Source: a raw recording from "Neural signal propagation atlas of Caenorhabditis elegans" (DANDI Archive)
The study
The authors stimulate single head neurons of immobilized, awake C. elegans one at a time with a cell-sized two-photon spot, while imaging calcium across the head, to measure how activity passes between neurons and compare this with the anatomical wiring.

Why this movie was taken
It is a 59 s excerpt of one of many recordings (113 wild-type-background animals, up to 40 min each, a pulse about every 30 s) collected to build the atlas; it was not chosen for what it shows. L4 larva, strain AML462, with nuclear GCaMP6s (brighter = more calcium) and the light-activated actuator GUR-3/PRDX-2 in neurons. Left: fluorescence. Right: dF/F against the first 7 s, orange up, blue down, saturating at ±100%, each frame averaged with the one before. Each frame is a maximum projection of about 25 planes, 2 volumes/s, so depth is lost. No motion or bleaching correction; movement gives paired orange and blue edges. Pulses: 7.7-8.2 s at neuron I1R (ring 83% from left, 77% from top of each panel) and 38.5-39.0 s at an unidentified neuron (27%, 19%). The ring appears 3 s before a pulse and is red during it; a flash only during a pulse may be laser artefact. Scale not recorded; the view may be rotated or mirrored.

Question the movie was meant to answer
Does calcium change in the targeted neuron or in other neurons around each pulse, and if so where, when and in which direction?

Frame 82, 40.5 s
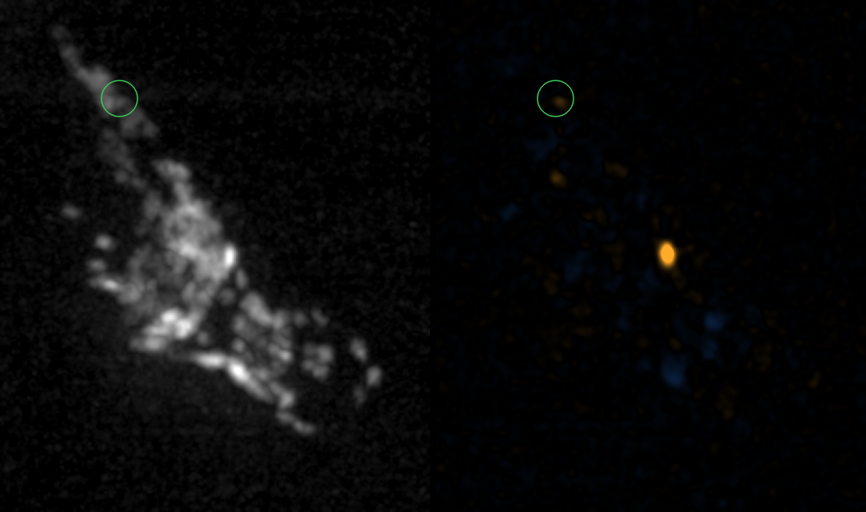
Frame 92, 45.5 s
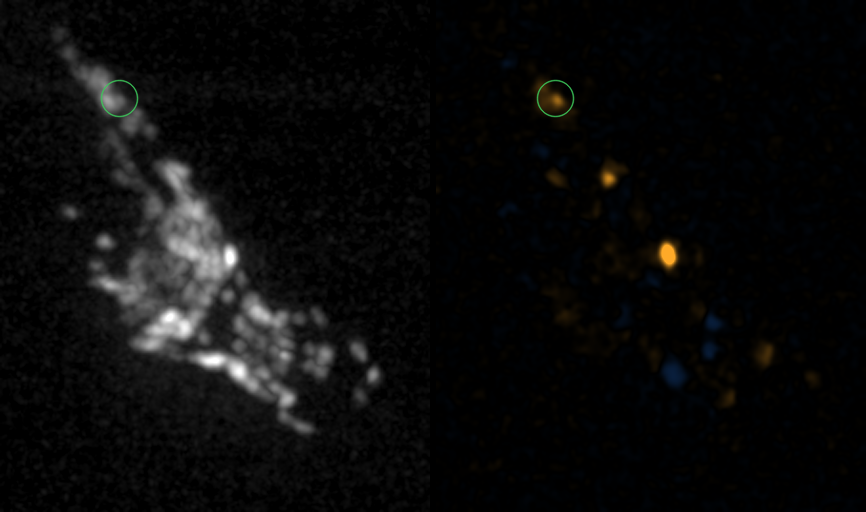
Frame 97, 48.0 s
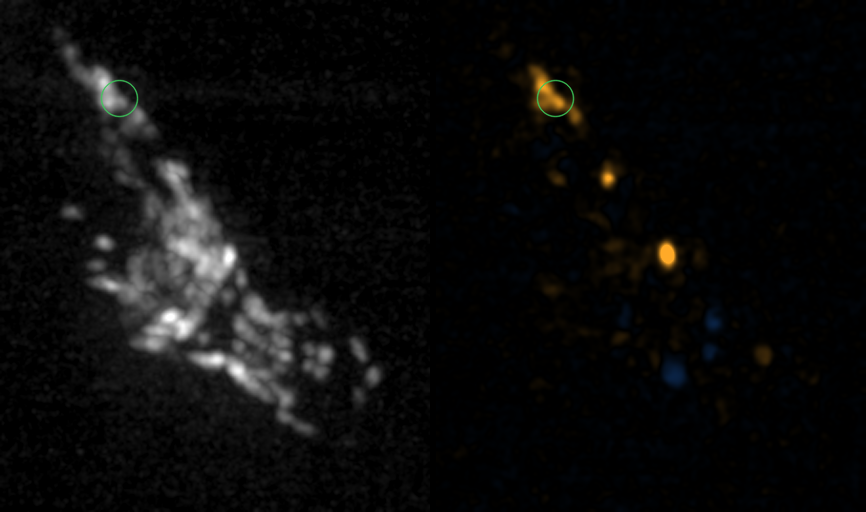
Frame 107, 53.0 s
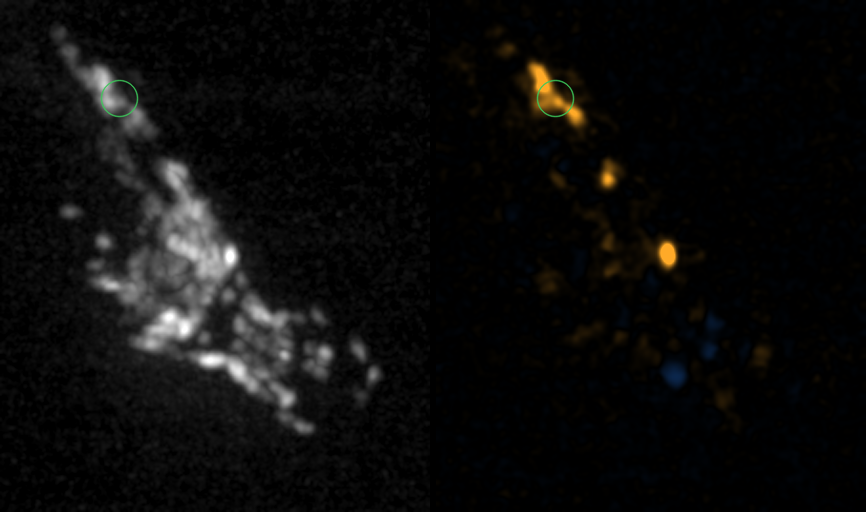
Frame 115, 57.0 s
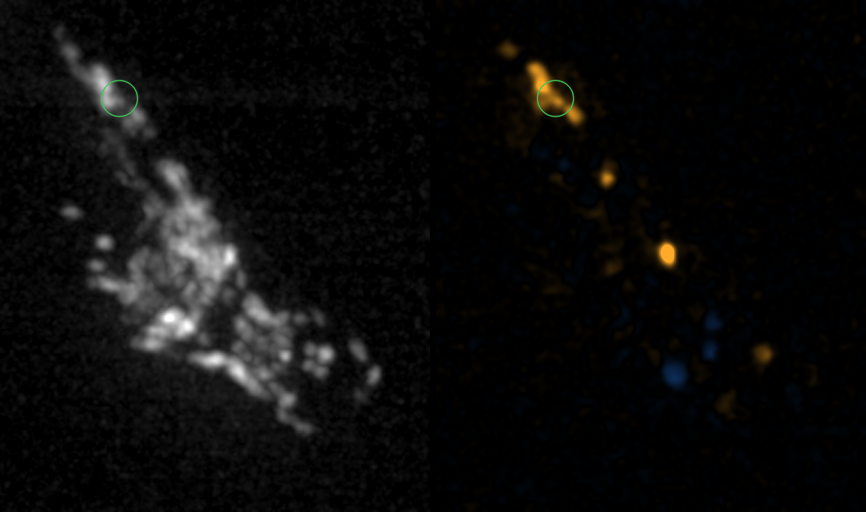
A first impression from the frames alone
A contiguous chain group switches on after the second pulse and outlasts it by about 20 s. Seen: the target rises slightly from 39.0 s and steps up at about 42-42.5 s. Neighbours on both sides join at about 46 s, and all are still more than twice baseline at 59.0 s. The neighbours keep climbing after the target levels off (48-53 s). Established: ventral motor neurons can share gap junctions and premotor input. Inference: the pulse may have tipped a coupled motor group into a self-sustaining state, because passive spread from the target would not let followers climb while the source is flat. A spontaneous motor-circuit event with coincident timing is the main alternative; overlap of crowded nuclei adds some apparent sharing.

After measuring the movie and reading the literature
Neighbouring cells join a stimulated neuron, seconds late
In one trial in one worm, a half-second light pulse on an unidentified neuron was followed by brightening of that neuron within about 1.5 seconds and, 4 to 9 seconds after the pulse, of two neighbours, one cell farther along the chain and one distant cell, all still bright when the movie ended; whether the pulse caused the group response is not established.

Untested first: this is one pulse on one unidentified neuron in one worm. Repeats, sham times, cell names and 3D volumes are not available, so neither cause nor mechanism is established.

What is seen is a partial, delayed recruitment. The aimed nucleus is flat before the pulse and up by 40-41 s (1.60 against 1.10 times baseline, p 0.001). Two neighbours show no rise at 40-42.5 s, reach a quarter of their rise at 45.5-46 s, peak near 2.8 and end near 2.4. A cell farther along the chain follows at about 48 s. Only 5 of 10 sites on or beside the chain take part, and 5 of 55 nuclei in the field rise by more than half.

The first reader's reading changes in two ways. A nucleus far from the chain rises before both touching neighbours, in 400 of 400 noise resamples, so this is not simple spread outward through contact. And a self-sustaining state is not shown: the target remains bright, a lagged copy of it explains about 90% of each neighbour's variance, and target and neighbours decline after 54 s. That lag is not a full account either, as its residual is about three times the noise.

The pulse as cause is likely but contested. In favour, the chain was quiet for 38 s, and 11 of 15 step groups in six movies began within 10 s of a pulse (p 0.004). Against, 8 of 12 post-pulse windows against 4 of 12 later ones is not significant (p 0.22); smooth fits put the target's onset before the pulse, although the direct check found no early rise; 6 of 55 nuclei had already changed before the pulse; and steps precede the pulse in another movie.

The preferred explanation, network or motor-command recruitment, rests on resemblance to Kaplan and colleagues, who saw slow rises and plateaus of retrovesicular motor neurons in immobilised worms. Those were spontaneous and identified; here the ganglion and cells are inferred. Spontaneous coincidence and local spread are serious rivals.

Could the processing have made it? Glare and drift could not account for it. The maximum projection could merge cells at different depths, so cell counts and the split between the target and its adjacent site are uncertain. The left-panel traces used here were lightly smoothed over planes but not averaged over time frames. The 59 s excerpt hides how often such events occur and when this one ended.

The source passages read do not describe it; Extended Data was not seen. What is left as new is one evoked-looking example of a known kind.

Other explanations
1. Spontaneous group event overlapping the pulse: about 25%. For: cells changing from 15-30 s; steps before the pulse in rec_16073432 (33.5-37.5 s, pulse 41.2 s); 4 of 15 groups across movies outside the 10 s post-pulse windows. Against: target flat until the pulse and up by 40 s; 11 of 15 groups follow pulses (p 0.004).
2. Local gap-junction or synaptic spread: about 20%. For: order along the chain; a lagged copy of the target (5-7 s, no delay) leaves 7% and 11% of the neighbours' variance, so a flat source does not rule out passive spread. Against: remote nucleus leads; the lag model's residual is about three times the noise floor (2.2% and 3.8%) and a 3.5 s delay cuts it to 5% and 8%; sites (152,130) and (124,129), beside the chain, do not clearly rise.
3. Off-target photoactivation of neighbours: about 5%. Against: no rise for 3.5 s after the pulse. Not tested for the adjacent site (108,100), which may share the target's light.
4. Motion, glare, ring or projection overlap: about 5%.
5. Slow actuator chemistry prolonging the target's response: compatible with any of these, untested.

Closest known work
PMC7014571 (Kaplan 2020, passages opened), the nearest: same - immobilised worms, slow rises and plateaus in several retrovesicular motor neurons within a nervous-system-wide cycle. Differs - spontaneous, identified cells, no single-cell pulse. Left as new: only that such an event followed a pulse on one cell of a similar-looking chain, once. PMC10632145 (source, passages opened): same method, variable multi-hop evoked responses; event not described. PMC11228852 (TWISP strain, opened): returned passage covers vitality, not response duration. PMC5780044, PMC2694797, PMC5364397 (search abstracts only): possible mechanisms, no test of this one.

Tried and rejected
Glare and drift: rejected. Neighbours directly activated: disfavoured, no rise for 3.5 s. Target rising before the pulse, as smooth fits implied: not supported by the direct check. Self-sustained state proved by climbing followers: rejected. Confinement to a contiguous chain: rejected (5 of 10 sites; remote nucleus leads). Simple lag as a complete account: not sufficient, residual three times noise. Per-nucleus pulse enrichment, 30 of 38, p 0.003: downgraded because nuclei are not independent; window-level p 0.22, group-level p 0.004. Chain correlations at 0-38 s (0.2-0.4 for target-neighbour): too noisy and too affected by shared blur to use.

